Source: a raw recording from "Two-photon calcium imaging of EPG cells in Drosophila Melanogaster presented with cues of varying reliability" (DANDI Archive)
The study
The authors image EPG (head-direction, or compass) neurons in head-fixed adult female Drosophila walking on an air-supported ball, and ask how cue reliability shapes the head-direction signal and how cues are combined and learned. Cues are a bright stripe on a 360-degree panorama and/or wind.

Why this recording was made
It is one of many, not chosen for what it shows. Closed loop (the cue moves with the fly's turns), early in the session, before any cue conflict. Stripe alone until 19.8 s (end of a 588 s block), then wind alone. Genotype 60D05/GCaMP7f; brighter means more calcium, a proxy for activity. The protocerebral bridge runs across the frame; each half maps the full circle of directions. Top: fluorescence, mean of 12 planes, so depth is lost. Bottom: rise above each pixel's 20th percentile in this clip; leftover brain movement also shows. 183 frames, about 0.33 s apart, 0 to 59.47 s, each averaging 3 volumes. Motion corrected in-plane, smoothed, rotated, possibly mirrored; no scale. Ball heading: about 460 degrees of turning by 13.5 s, still until 21 s, back-and-forth turns until 39 s, still until 48 s, a brief turn, then still from 51 s.

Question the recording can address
Where along the bridge is activity, and how does it relate to the fly's turning and the change of cue?

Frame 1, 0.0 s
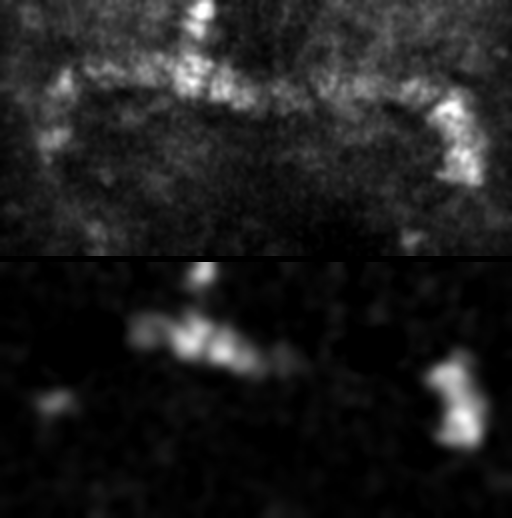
EPG neurons are the fly's compass cells. Their dendrites tile the ring-shaped ellipsoid body, and their axons fill the glomeruli of the protocerebral bridge, the arch seen here. From other work, local excitation and broad inhibition sustain one bump of activity on the ring, which appears in the bridge as one bump per half. Turning signals shift the bump, while visual and wind inputs, carried by ring neurons, anchor it to the world. The experiment asks how well the bump keeps tracking heading when the stripe is replaced by wind.

The compass is now holding a well-defined heading, with the stripe as its only external cue. In one half, GCaMP signal is concentrated in the inner glomeruli near the midline; in the other, it fills the outermost ones, while the glomeruli between are dim. This offset is expected because both halves map heading in the same direction along the bridge. The weaker activity at the first half's outer tip is probably that bump wrapping around, since a half's two ends represent neighbouring headings. The bright spot beyond the arch is probably an EPG cell body or neurite. One frame cannot show whether the bump is moving.

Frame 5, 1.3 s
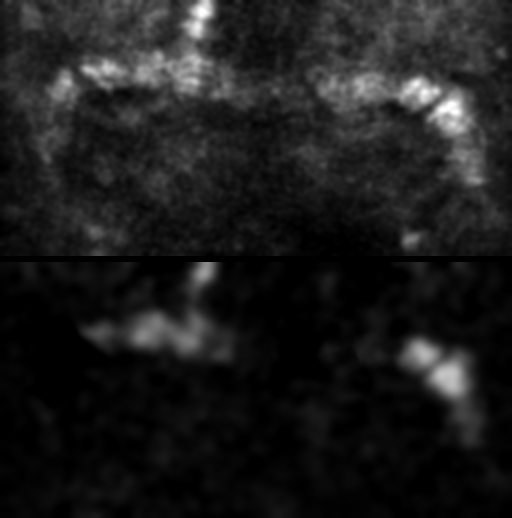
The compass is now rotating: both bumps slide the same way along the bridge, outward from the midline in the first half and inward from the outer tip in the second. In the second half, the outermost glomeruli lose GCaMP signal while a previously dim inner neighbour lights up, most clearly between 0.7 and 1.0 s. In the first half, the glomeruli nearest the midline dim as activity spreads outward. Its outer tip has also faded, which supports the earlier wrap-around reading.

The shift is about one and a half glomeruli, or roughly 70° in the known map of 45° per glomerulus, and matches the fly's turn: the ball rotates 81° in the first 1.5 s. From other work, PEN neurons of one bridge side become more active during a turn and excite EPG cells one step along the ring, moving the bump (PMC5440168); the moving stripe would reinforce that shift. The first half's bump is also weaker and broader, perhaps because rising and decaying calcium overlap as it moves.

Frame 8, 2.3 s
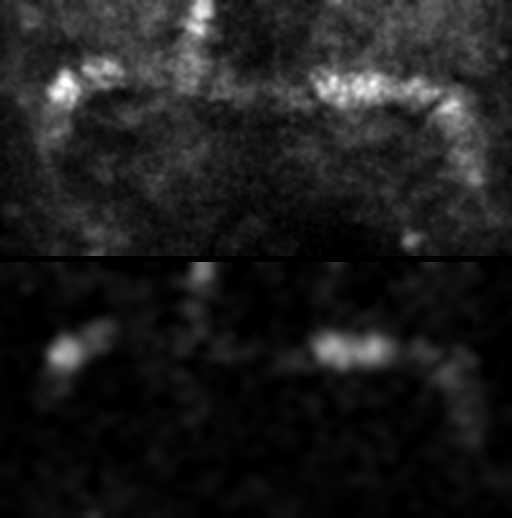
The compass swings further in the same direction, by roughly two glomeruli in each half, or about 90° in the known map. At 1.6 s, old and new positions in the second half are active together; by 2.0 s, activity has largely moved to a pair nearer the midline. In the first half, activity moves from the middle glomeruli to the outer bend. The matched shifts suggest one ring bump read out twice.

The bump now runs ahead of the fly. About 60° of its travel falls within one third of a second, yet the ball turns only 60° over the whole 1.5 s from 1.5 to 3.0 s, so the bump has moved roughly twice as far as the body. A brief fast turn between the heading readings could explain part of the jump; a handover in which the stripe or strong PEN input pulls the bump too far is another possibility. With three volumes averaged, a fast slide cannot be told from a jump.

By 2.3 s the new position strengthens and advances more slowly. The first half's bump also tightens, which supports movement as the cause of its earlier breadth.

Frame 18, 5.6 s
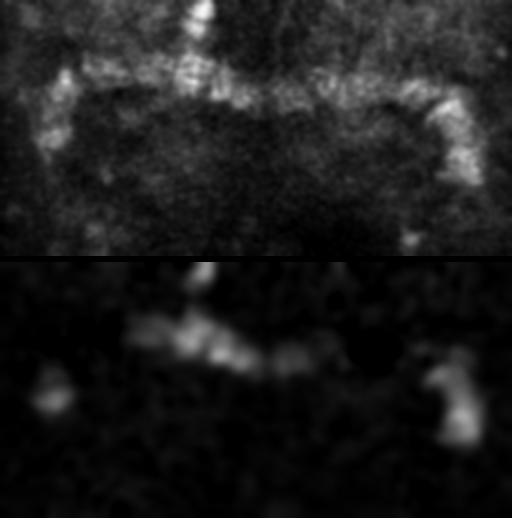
The compass loses its single bump for over a second and rebuilds it on the far side of the ring, with the stripe still present. By 2.9 s, activity in the first half slides from the bend to the outer tip, and in the second it spreads toward the midline. Meanwhile the opposite ends, the first half's inner glomeruli and the second half's outer ones, begin to light up. From about 3.6 to 5.2 s nearly every glomerulus is weakly active, with old and new positions lit together, so the two halves signal almost no direction.

The ball turns only about 20 to 30° per second here, so fast turning outrunning calcium clearance is an unlikely cause. Two ring positions competing, perhaps through weakened inhibition or disagreement between turning and stripe inputs, fits better, but inhibition is not imaged.

By 5.6 s the bump is sharp again and the second half's glomeruli beside the bend are quiet, probably because inhibition has suppressed the old position. The pattern resembles that at 0 s, as if a full circle were complete, yet the ball has turned only about 210°. The compass has therefore gained a lead of roughly 130° on the body. Whether it travelled forward or was re-formed in place cannot be followed through the diffuse phase.

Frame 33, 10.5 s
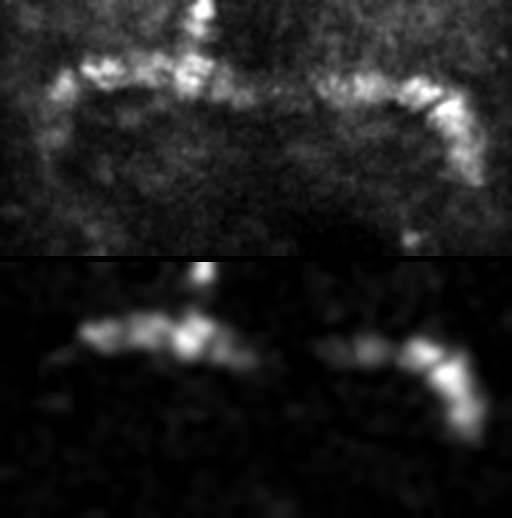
The compass now moves more slowly than the fly turns, and its bump grows stronger and better defined. From 5.6 to 9.8 s, activity creeps in the same direction as before. In the second half, the peak moves from the outermost glomerulus to its inner neighbour by 7.8 s, while in the first half the outward flank fills in and the wrapped-around activity at the outer tip fades. That is a little over one glomerulus, about 55°, in four seconds, while the ball turns about 120°. The lag works off much of the lead that the bump gained during its diffuse phase, as if the stripe were pulling it back into register; a low gain of the turning input would look the same. The brightening may reflect calcium building up as the same EPG cells keep firing, or stronger excitatory drive; the movie cannot separate these.

By 10.5 s, the leading edge in both halves reaches one or two glomeruli further, while the original peaks stay bright. This matched forward spread comes as the ball's turn quickens, to 66° between 9.0 and 10.5 s, with newly recruited EPG cells lighting up before calcium at the old heading clears.

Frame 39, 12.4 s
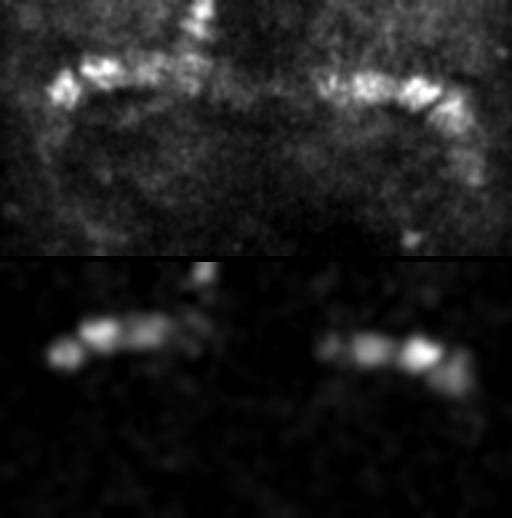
The compass completes the shift begun at 10.5 s, moving one to one and a half glomeruli (very roughly 45 to 70° in the known map) in the same direction as before. The earlier forward spread did not lead straight into a fast turn: until 11.4 s the bump stays stretched while its original peaks slowly dim. The handover then takes about a second. In the first half, the inner glomeruli fade as the outer bend lights up; in the second, the outermost glomeruli go quiet as the peak moves inward.

The matched timing again fits one ring bump read out twice, and the ball was still turning. Probably PEN drive recruits EPG cells ahead while inhibition silences those behind, with slow calcium clearance prolonging the overlap. The bump also tightens as its trailing side clears.

The spot beyond the arch dims along with the first half's inner glomeruli, supporting its reading as part of EPG cells tuned to the old heading.

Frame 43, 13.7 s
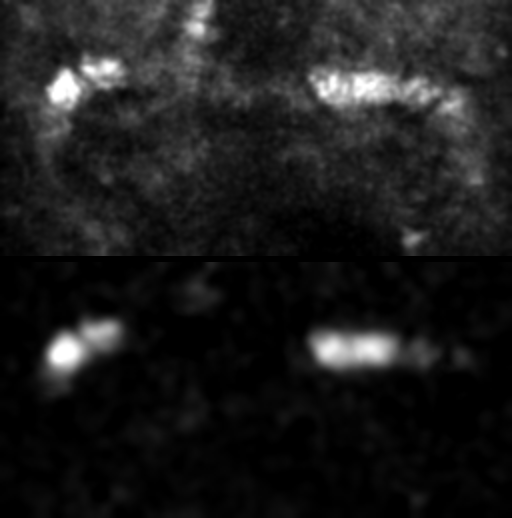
The compass makes a last step of about one glomerulus in the same direction, then settles as the ball stops turning near 13.5 s. The step, about 50°, matches the ball's last 45°. In the first half, activity concentrates on the outer bend as the inner flank clears. In the second, the second and third glomeruli from the midline brighten while the former peak stays strong until 13.1 s, then fades quickly. From 13.4 to 13.7 s the position barely changes; the remaining dimming behind the bump is probably calcium clearing from EPG cells that are now inhibited.

The bump is now compact and bright, about two glomeruli wide per half. This fits the loss of turning drive, with local excitation and the stationary stripe probably holding it in place.

The bump lies close to where it was at 2.3 s, and the fly faces within about 10° of its heading then, one lap earlier, so the stripe-based map has come back into register after the diffuse phase. Since 0 s the bump has covered about 520° to the ball's 460°, an excess of a little over one glomerulus. That makes a lasting reversal during the diffuse phase unlikely.

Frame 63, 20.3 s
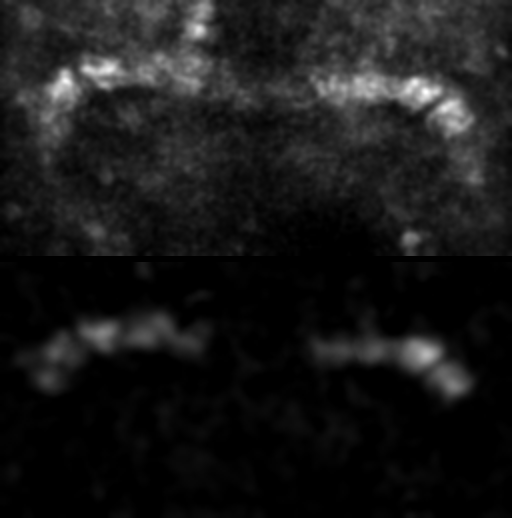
The compass weakens while the ball is still, nearly holds its place as long as the stripe is on, then slips when the stripe goes off. From 13.7 to 18.6 s, GCaMP signal at the bump's peak falls to roughly half. The balance flickers toward the earlier headings: in the second half, the fourth glomerulus from the midline is recruited by 14.7 s, drops back by 16.7 s and recovers by 18.0 s, and the fifth appears faintly from 19.3 s. Yet the bump's centre has moved only about 10 to 15° by 19.6 s.

After the stripe goes off and wind begins at 19.8 s, the centre swings back about 30° within roughly half a second, against the earlier rotation and with no measured turn. In the second half, the second and third glomeruli fade and the fourth and fifth dominate; in the first, activity spreads from the outer bend toward the midline.

Lower activity fits reduced movement-related drive, known from other work (PMC9729112). A weak bump is probably easier to push. The timing suggests that removing the stripe released it or that wind pulled it, but drift and unequal PEN input remain possible for a single event.

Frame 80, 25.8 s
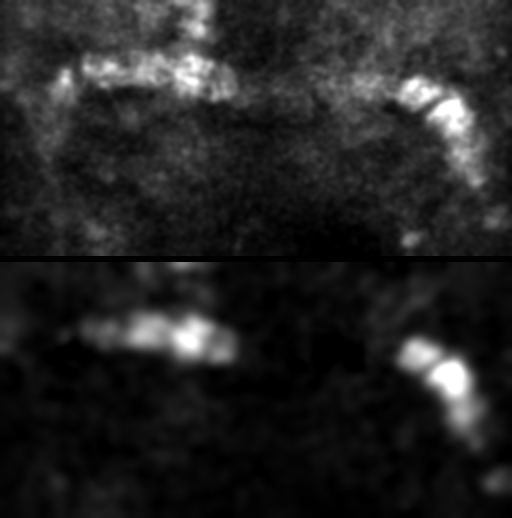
The compass regains a strong bump as the fly starts turning under wind alone, and the bump moves both ways along the bridge with the ball. At 21.2 s, just as turning resumes, activity is still weak, broad and displaced by about one glomerulus from its resting place under the stripe. By 22.2 s, the first half's outer bend and the second half's second to fourth glomeruli from the midline are bright, a shift of about one glomerulus in the original direction. The timing supports movement-related drive, though wind may also contribute. The ball turns only 28° in that direction between 21.0 and 22.5 s, while the bump moves about 45°, so part of the shift may be a return to its place before the switch.

The bump then holds until about 23.9 s. Its balance begins to tip the other way by 24.8 s, and by 25.8 s it has moved roughly two glomeruli, or about 90°, toward the first half's inner and the second half's outer glomeruli. Former positions fade in both halves. The ball reverses too, by 45° between 24.0 and 25.5 s and a further 74° by 27.0 s, so PEN input has probably switched sides. The stripe is therefore not needed for a sharp bump that follows a reversal.

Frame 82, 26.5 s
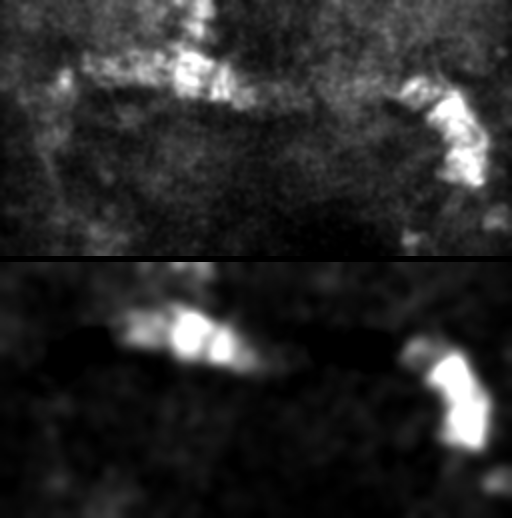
The compass keeps rotating in the reversed direction under wind alone, by roughly one more glomerulus (about 45° in the known map), and its bump strengthens. The main handover takes only about a third of a second. By 26.1 s the second half's outermost glomerulus, dim at 25.8 s, is strongly active while the inner flank fades. In the first half, activity retreats from the outer side and recruits the glomeruli nearest the midline. By 26.5 s the recruited glomeruli brighten further, but position changes less.

The fly is in its fastest reversed turn, 74° between 25.5 and 27.0 s, with PEN input probably exciting EPG cells ahead while inhibition silences those behind. The former peaks stay bright in both halves, probably because the bump spans about two glomeruli and still includes them, although slow calcium decay could add to this. The stronger signal may reflect movement-related drive or calcium still accumulating, but tissue outside the bridge also brightens by about a tenth, so a depth shift of the brain may contribute. Since the bump began to reverse it has moved about as far as the ball, which shows coherent rotation without the stripe, not whether wind is anchoring it.

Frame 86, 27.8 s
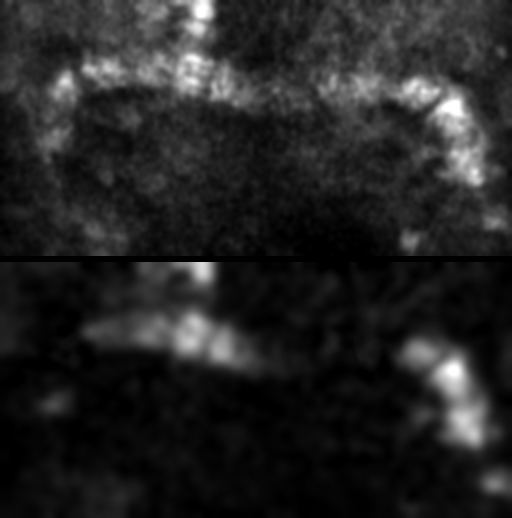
The compass stops rotating and its bump loses strength almost in place. Over about 1.3 s, GCaMP signal falls steadily in the first half's inner glomeruli and the second half's outer ones, and no new glomerulus takes over. The ball's fast reversed turn has ended by about 27.0 s, so movement-related drive has probably dropped and calcium is draining from EPG cells that fire less.

The dimming is uneven. In the second half, the outermost glomerulus falls below its inner neighbour and the next one inward brightens slightly, while faint activity spreads outward in the first half. This matched tilt, less than one glomerulus in the original direction, fits the ball, which creeps back 20° that way between 27.0 and 28.5 s.

Glomeruli that were darkest at 26.5 s, including those toward the middle of the second half, recover slightly, probably because a weaker bump recruits less inhibition.

The spot beyond the arch keeps brightening for about a second after the first half's inner glomeruli have peaked, then levels off as they fade. A cell body or neurite of EPG cells tuned to this heading, with slower calcium than the bridge terminals, fits that delay.

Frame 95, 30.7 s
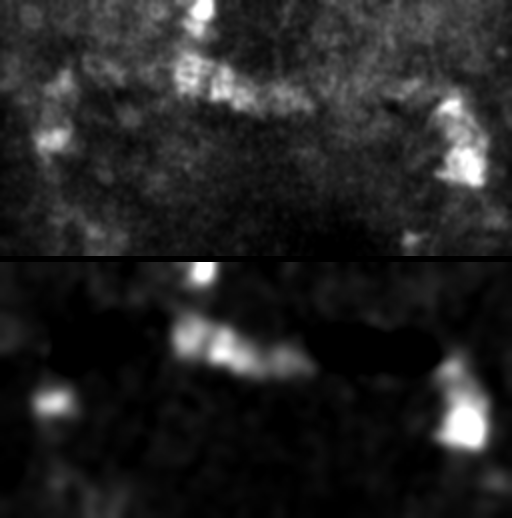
The compass first rebuilds its bump in place, then rotates about one glomerulus further in the reversed direction. From 28.8 to 30.1 s, GCaMP signal climbs in the glomeruli already active while the first half's outward flank and the second half's inner glomeruli fall dark. Stronger EPG firing probably recruits more broad inhibition, the opposite of the weakening at 27.8 s. The ball turns only 8° between 28.5 and 30.0 s, so turning alone hardly explains the gain; walking straight ahead or wind could.

The shift comes mostly between 30.1 and 30.7 s. In the second half, the outermost glomerulus becomes dominant as its inner neighbour fades; in the first, activity spreads toward the midline and into the second half's innermost glomerulus. The first half's outer tip lights up simultaneously, as expected if the bump is wrapping around. The ball turns the same way, by 25° between 30.0 and 31.5 s, but the bump moves about twice as far. PEN input probably drives part of the step, with a wind-driven correction or drift adding the rest.

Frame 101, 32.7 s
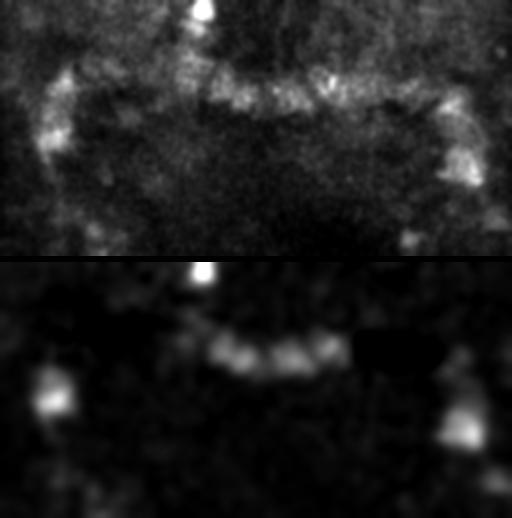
The compass carries its bump further in the reversed direction although the fly has begun turning the other way. The shift is gradual, a little over one glomerulus in two seconds, across the point where each half of the bridge wraps from one end to the other. In the second half, the outermost glomerulus and its inner neighbour lose GCaMP signal, while beside the midline a second glomerulus joins the innermost from about 31.7 s. In the first half, the inward-moving bump's trailing side fades as activity at the outer tip spreads toward the bend. Recruitment at the opposite ends supports the wrap-around reading.

The ball reverses at about 31.5 s and turns 33° in the original direction by 33.0 s, so PEN input tied to turning should push the bump back, not onward. Drift of a compass without its visual anchor, as seen in flies walking in darkness (PMC5440168), or a pull from wind toward a different bump position could drive it; the movie cannot choose. With old and new positions both lit, the bump is broader and its peak weaker.

The spot beyond the arch stays bright as the first half's inner glomeruli fade, in keeping with its slower calcium.

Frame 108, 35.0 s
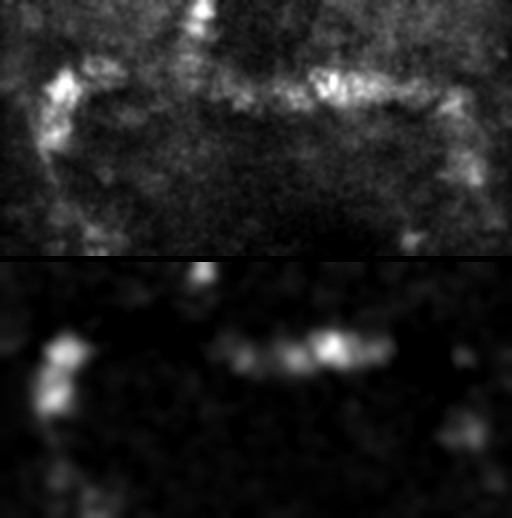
The compass completes its wrap, moving about one more glomerulus in the reversed direction while the ball turns steadily the other way. The second half's outermost glomerulus fades after 33.0 s, while the second from the midline brightens to become the peak and the third joins by 35.0 s. In the first half, the inner glomeruli fade as activity spreads from the outer tip to the bend from about 34.0 s. The ball's heading rises from 391° at 33.0 s to 401° at 34.5 s and goes on rising, so this shift is not the compass following the fly's turn. A pull from wind toward a different bump position, or drift without the stripe, remains possible. Broad inhibition and calcium clearance probably quiet the trailing side.

The bump now approaches its 22 to 24 s position from the opposite side, after nearly a full circle in reverse, about 300°. Over the same time the ball has turned back only about 75°. The bump therefore no longer stands for the heading it marked then: the compass's offset from the ball has slipped by more than half a circle.

The spot beyond the arch also dims, after the nearby glomeruli, as expected for a cell body or neurite with slower calcium.

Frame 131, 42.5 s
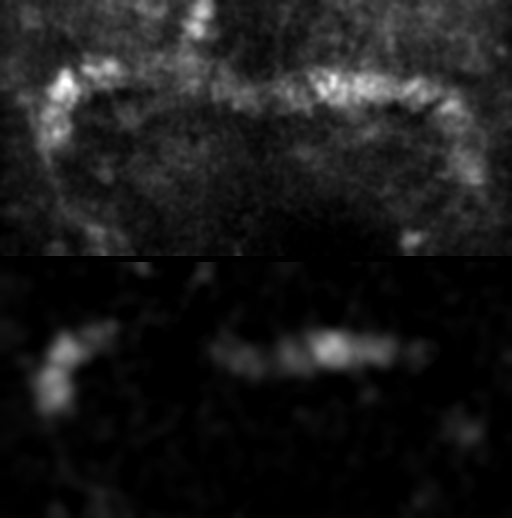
The compass makes a quick out-and-back swing, then weakens almost in place once the fly stops turning. By 37.6 s the bump has moved roughly one glomerulus in the original direction: activity shrinks to the first half's outer tip and the second half's innermost glomeruli, and strengthens at the opposite end of each half. By 38.6 s it has swung back slightly past its 35.0 s position and is much stronger, now on the bend and the second and third glomeruli from the midline. The return fits the ball, which turns 55° in the reversed direction between 37.5 and 39.0 s, with PEN input probably driving it. The outward swing fits less well: the ball's 37° turn that way had ended by about 36.0 s, before most of the swing, so it came late or had another cause.

After the ball stills near 39 s, GCaMP signal falls steadily to 42.5 s, and weak activity remains on both flanks of the bump. Reduced EPG firing and weaker inhibition could explain this. Because the bump also weakened at rest under the stripe, stopping is a likelier cause than loss of the stripe. Its centre stays within about 20°, much as it did at rest under the stripe, so wind may be steadying it, though a few seconds cannot show that.

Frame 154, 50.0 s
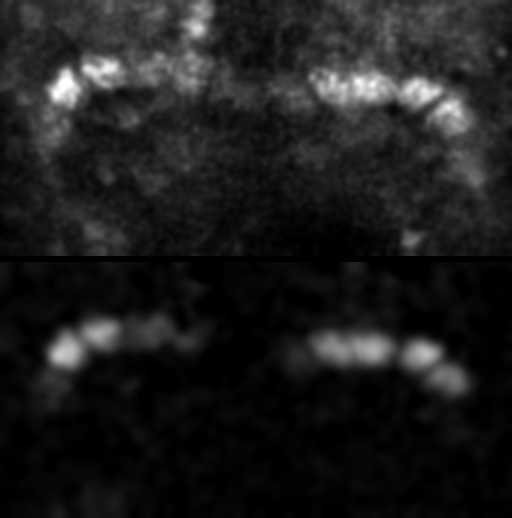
The compass idles, then switches back on as the fly turns. While the ball is still, GCaMP signal keeps falling in both bumps until 47.4 s, and weak activity beside the midline fades too. The bump also tilts by less than one glomerulus in the reversed direction: the first half's outer tip fades faster than the bend, and the second half's activity evens out toward its outer side. So the steadiness noted at 42.5 s was not complete.

By 49.0 s, just after turning resumes, both bumps are much stronger and have moved nearly a glomerulus further the same way. The ball, however, first turns 29° in the original direction by 49.5 s, so this first step runs against the measured turn. At 49.7 s the bump briefly swings back by about half a glomerulus, perhaps a delayed response to that turn, and by 50.0 s it moves the reversed way again, reaching the next inner glomeruli in the first half, faintly, and the next outer one in the second. By now the ball is reversing too. PEN input probably recruits EPG cells ahead, while the still-active former peaks broaden the bump, partly through lingering calcium. The rebound again ties bump strength to movement, with wind present throughout.

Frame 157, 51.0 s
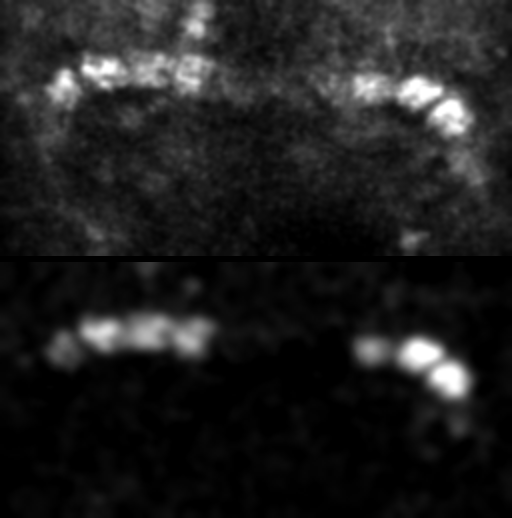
The compass completes the turn begun near 48 s, moving one to one and a half glomeruli further in the reversed direction, about two since 47.4 s (very roughly 90°). This last step follows the ball, which turns 86° the same way between 49.5 and 51.0 s. By 50.3 s the second half's two outer glomeruli overtake the inner pair, while in the first half the outer bend begins to fade as its inner glomeruli brighten. Position then changes less from 50.6 to 51.0 s, fitting the ball coming to rest near 51 s.

EPG firing at the new heading is probably being reinforced by local excitation, as the second half's outer pair stays bright. Broad inhibition probably quiets the trailing cells, whose remaining signal may be clearing calcium.

The second half's bump looks compact and the first half's spreads over about three glomeruli, but this need not mean unequal EPG firing: the second half shows fewer, larger separable glomeruli in this view, and once each is scaled to its own range the two bumps are equally wide.

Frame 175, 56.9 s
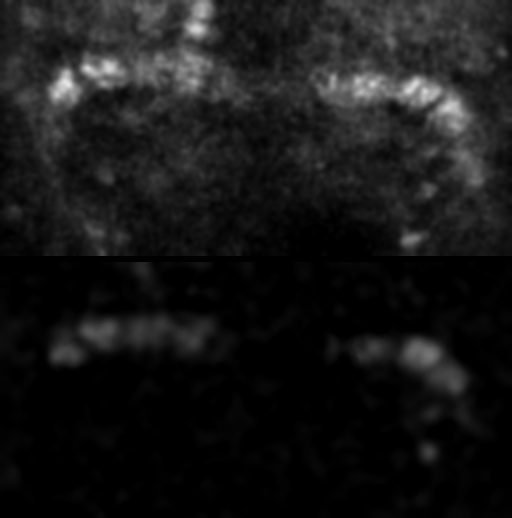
The compass idles again: once the fly stops turning, its bump fades almost in place for six seconds. In the second half, the outermost bright glomerulus drops first, by 52.0 s, leaving its inner neighbour as the peak; both then dim steadily. In the first half, the inner glomeruli weaken as the one just inside the bend stays relatively strong. This matched tilt, under one glomerulus in the original direction, occurs with the ball still, so it is probably small drift or settling after the turn.

Trailing glomeruli cleared within about a second in earlier turns, so this slower fade probably reflects gradually falling EPG firing, as movement-related drive wanes and local excitation sustains a weakening bump. It is the third such decline at rest, once under the stripe and twice under wind.

The two bumps stay equally wide on the ring while they fade, so the inhibition that keeps them narrow probably persists at low activity.

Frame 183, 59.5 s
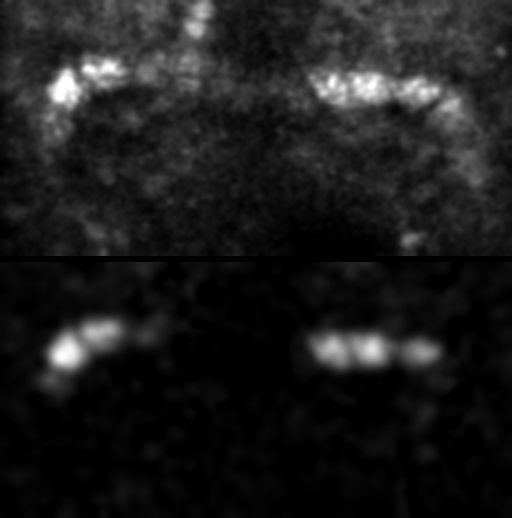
The compass abruptly reactivates and shifts about one glomerulus in the original direction. Until 58.5 s the weak bump stays nearly in place, and the ball's heading is still. By 59.1 s the first half's bend and the second half's second and third glomeruli from the midline have brightened strongly, while the second half's former peak stays lit. By 59.5 s the first half's inner glomeruli and the second half's outer flank have dimmed, probably through broad inhibition and calcium clearance.

The last heading reading is at 58.5 s, just before the shift, so a new turn may be starting unrecorded. That is the simplest reading, because the rebound at 48 s came with movement and EPG bumps are known to be larger when flies turn (PMC9729112) or walk (PMC5440168). A delayed wind-driven correction or internal drift would look the same here.

The bump returns close to where it lay at about 49 s, early in the last turn, and stops slightly short of its resting place before that turn.

